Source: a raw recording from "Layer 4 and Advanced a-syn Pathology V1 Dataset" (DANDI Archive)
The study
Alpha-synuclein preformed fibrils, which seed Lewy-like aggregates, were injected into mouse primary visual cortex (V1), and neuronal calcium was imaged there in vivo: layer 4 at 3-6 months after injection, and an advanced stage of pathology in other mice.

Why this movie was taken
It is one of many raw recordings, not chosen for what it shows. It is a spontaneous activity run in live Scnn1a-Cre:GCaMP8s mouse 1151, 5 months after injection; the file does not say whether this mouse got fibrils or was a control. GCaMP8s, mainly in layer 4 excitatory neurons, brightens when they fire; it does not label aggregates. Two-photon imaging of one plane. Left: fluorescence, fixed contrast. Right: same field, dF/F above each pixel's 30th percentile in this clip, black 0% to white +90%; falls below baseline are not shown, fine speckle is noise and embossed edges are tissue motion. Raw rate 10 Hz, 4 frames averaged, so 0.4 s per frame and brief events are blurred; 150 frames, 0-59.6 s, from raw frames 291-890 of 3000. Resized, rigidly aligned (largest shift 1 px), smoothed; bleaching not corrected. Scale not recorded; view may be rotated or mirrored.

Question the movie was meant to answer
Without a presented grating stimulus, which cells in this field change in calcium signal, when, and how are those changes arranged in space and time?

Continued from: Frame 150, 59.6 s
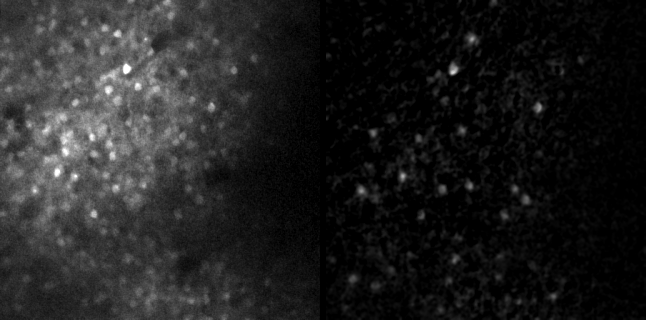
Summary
Layer 4 excitatory neurons relay thalamic input through recurrent connections. With no grating, this field shows sparse activity in episodes, with several of the same neurons returning. Of about 110 somata that brighten visibly, typically three exceed +40% at once and never more than about 15. An upper soma is strong from 12.4 to 20.0 s, joined by one below the centre from 15.6 s. An upper pair and a flank neuron lead about a dozen cells from 22.4 to 28.0 s, then wind down by about 33 s. A lower-flank soma takes over from 34.0 s. The same upper soma fires again from 38.0 s and the same flank neuron from 38.8 s. Many moderately active cells, including the pair, appear from 44.0 to 47.2 s, then contract to a few, with the flank neuron strong again at 51.2 s. The upper soma returns once more by 59.2 s.

Weak neuropil rises recur irregularly, near 4.8, 12, 15.6, 19.6, 22.4 to 27.6, 30.8, 34, 38.8, 46, 51.2 and, largest, 54.8 s. Their size does not track the small sideways shifts (all under 1 px), so common input is the likelier source, although axial movement is unmeasured. In mouse V1, neuropil activity is known to be coherent over at least 200 µm [PMC5519560]. Strong somata commonly outlast these rises, so repeated spiking probably sustains individual signals.

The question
The movie answers this partly. A small minority of layer 4 somata rise strongly for seconds, scattered through the dense region with a few in the lower patch. Membership changes between episodes, but about ten of the 35 strongest cells have at least two separate bouts. Neighbours sometimes rise together, as with the upper pair at 22.4 s, but often separately, as with the flank cells at 38.8-40.0 s. Only the closest somata correlate clearly, and overlapping light may add to that. Shared neuropil rises reach the parts of the field within one 0.4 s frame, so no spreading wave is resolved, and no fixed sequence is evident. Faint cells are less certain because the plane may drift. Averaging hides spike timing, and the sparsely labelled side is poorly sampled. Another run from this mouse and one from a second mouse, treatments also unknown, show similarly sparse, recurring activity, so nothing can be said about synuclein.

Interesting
1. Twelve of about 27 cells that stand out at 17.6 s do so again at 59.6 s, but only one does at 47.2 s. An ensemble could be reactivating. However, the fine texture between somata changes in steps at 19.6-22.4 s and partly returns at the end, so tissue returning toward the same depth is at least as likely. Confidence in the recurrence is good, and low for an ensemble. Volumetric imaging with an inert red label would separate them.

2. A few neurons stay bright far longer than GCaMP8s takes to decay, notably from 22.4 to 28.0 s, and strong signals then take about 1 to 3 s to halve. In mouse V1 the indicator's median half-decay after a stimulus is about 0.14 s [PMC10060165]. Tapering repeated spiking is probable. Slow calcium clearance linked to pathology is a weaker guess: in layer 2/3 of fibril-injected mice, calcium transient kinetics were unaltered, though spontaneous activity and synchrony rose [PMC8643497]. Targeted electrical recording, with aggregate staining afterwards in identified mice, would test this.

3. Neuropil rises often start or boost firing, as at 22.4, 34.0 and 54.8 s, yet somatic firing can separate from them, as at 40.0 s. Widespread input may recruit only some cells, which then continue on local drive. Confidence is moderate. Pupil, running and thalamic axon recordings, with motion regressed out, would help.

